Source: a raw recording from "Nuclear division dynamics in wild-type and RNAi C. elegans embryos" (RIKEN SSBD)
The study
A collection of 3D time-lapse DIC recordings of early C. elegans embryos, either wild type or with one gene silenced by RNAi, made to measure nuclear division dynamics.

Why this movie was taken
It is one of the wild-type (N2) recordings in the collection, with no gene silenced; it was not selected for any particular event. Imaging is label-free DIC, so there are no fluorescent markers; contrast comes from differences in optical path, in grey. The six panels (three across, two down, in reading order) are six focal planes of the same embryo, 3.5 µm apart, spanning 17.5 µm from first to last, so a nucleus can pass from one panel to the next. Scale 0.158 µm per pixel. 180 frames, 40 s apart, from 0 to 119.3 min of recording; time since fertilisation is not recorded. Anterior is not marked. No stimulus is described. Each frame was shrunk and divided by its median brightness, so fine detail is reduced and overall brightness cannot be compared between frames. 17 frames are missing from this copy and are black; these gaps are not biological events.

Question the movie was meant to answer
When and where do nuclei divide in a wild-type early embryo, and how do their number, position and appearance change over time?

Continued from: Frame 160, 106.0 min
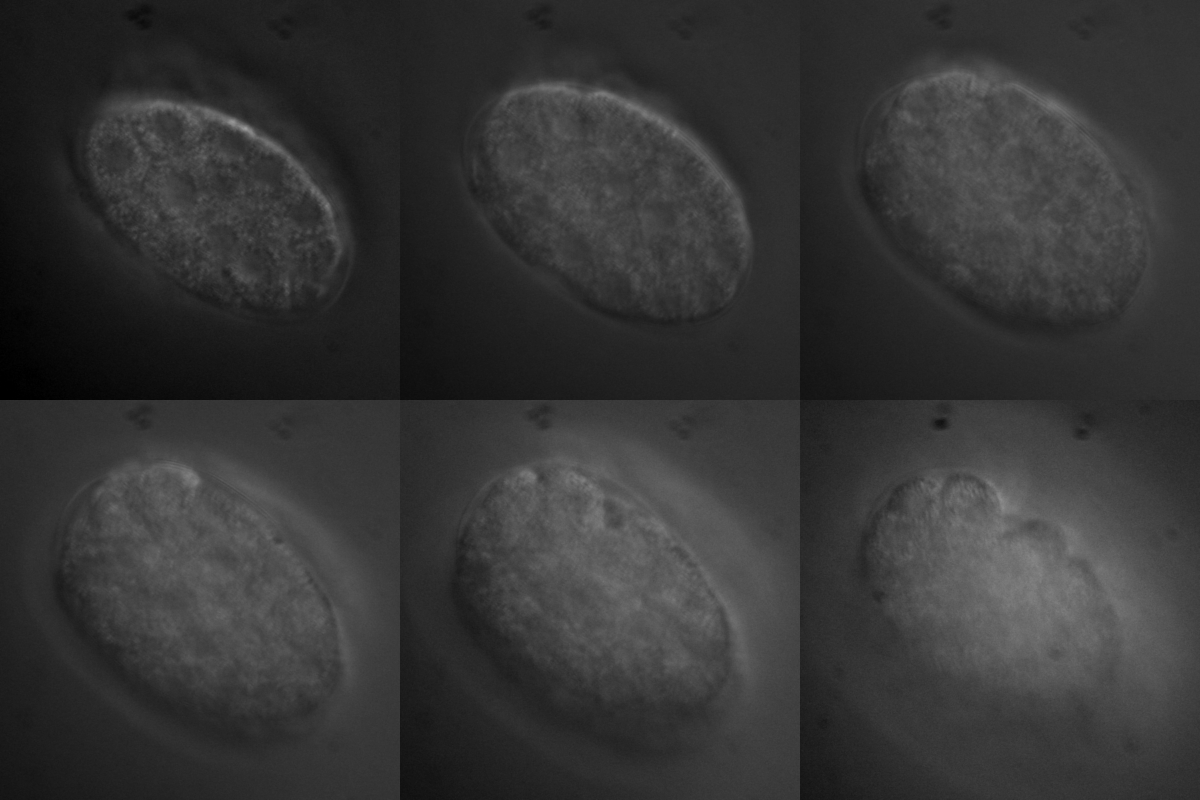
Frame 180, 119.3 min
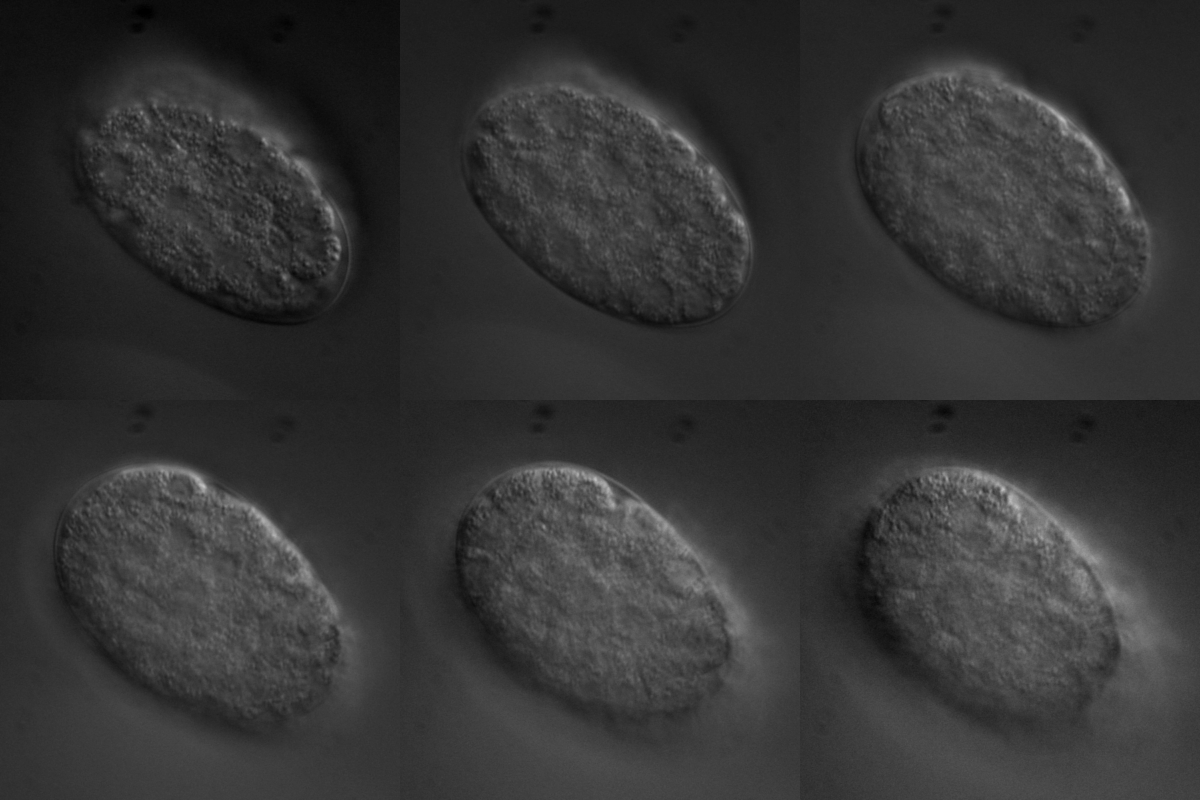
The embryo spends most of this interval in interphase, and its surface cells then start another mitotic round as the recording ends, again from the posterior. Smooth, round nuclei are sharp again in the shallow planes from 108.0 to 114.0 min, confirming that their fading at 106.0 min was optical. Shallow nuclei in the posterior half lose their outlines first, at about 114–116 min, and a cell at the posterior tip bulges out by 117.3 min. Several anterior and ventral nuclei stay round until 117–118 min, and some dim only by 119.3 min, as cells along that surface begin to bulge individually. Envelope breakdown and mitotic rounding explain this best, although no furrow can be followed. The posterior leaders may be C's descendants, about 30 min after their last division, with the AB cells just starting the step from 32 to 64.

The domed posterior cells of the deep ventral flank flatten between 108.0 and 114.6 min, and the cleft shrinks to a shallow notch. Cells closing over the ingressed gut precursors would produce this, helped by renewed adhesion and cortical relaxation, but no inward movement is visible in this interval.

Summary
The embryo partitions a fixed volume into ever more cells, each lineage on its own clock. Nuclei exclude yolk granules, so they vanish at envelope breakdown and return as smooth areas after division. The zygote was entering or already in mitosis at 0 min and cleaved by 6.7 min. AB began furrowing around 18 min and P1 at 20–21 min, giving four cells. ABa and ABp divided at about 31–33 min, EMS at 36–38 min and P2 at 40–41 min, making eight cells. The embryo turned about its long axis as P2 divided, and partly turned back near 54 min. AB rounds followed at about 45–50, 63–66 and 91–95 min. Between them MS divided at 54–55 min, E at 56–57, C at 58–60, probably P3 near 65–66, MS's daughters at 75–79 and C's daughters from about 85. From 77 min Ea, then Ep, moved inward on the posterior ventral flank, and a cleft above them stayed open until about 112 min. A last round began at the posterior near 114 min.

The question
The movie answers this largely up to about 24 cells and partly after that. Division times and positions are clear for the zygote (centre, long axis), AB (obliquely) and P1 (long axis), AB's daughters (partly through depth), EMS (anterior–posterior), P2 (posterior, into a large shallow and a small deep cell), MS, E and C. Each cycle shows nuclei enlarging, fading and reappearing. Later frames show more numerous, smaller nuclei, and intervals between AB rounds lengthen from about 15–17 min to about 25–28 min, while Ea and Ep keep their nuclei for about 40 min after E cleaves. Exact counts and most identities are lost after about 70 min. Nuclei cross planes, frames are missing, and contrast falls around 106 min. The apparent final round lacks visible furrows.

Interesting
1. The cleft is probably part of gastrulation. Ea's nucleus moves nearly 5 µm inward between 77 and 93 min and Ep's about 3 µm, while a neighbouring nucleus in the same plane keeps its depth, and cells then close over Ea. In other work Ea and Ep ingress first, at the 26-cell stage (PMC4152275). I am fairly confident of the movement and less so of the identities after 70 min. Labelled E nuclei and apical myosin would test both.

2. The near-rigid turn at 39–40 min coincides with P2's cleavage, and the opposite roll near 54 min with mitosis in MS and E. I am fairly sure of the rotations because nuclei on opposite sides change depth in opposite directions, but unsure of their cause. Comparing compressed and uncompressed embryos, with P2 division delayed, would separate repacking from mounting compression.

3. Small, round protrusions bulge from the anterior, ABa-derived end at 50.7–51.3 min and are gone by 52.7 min. So short a life favours cortical blebs over polar bodies, although a polar body slipping out of focus is possible. Histone and membrane markers would show whether they contain DNA and remain connected to a cell.

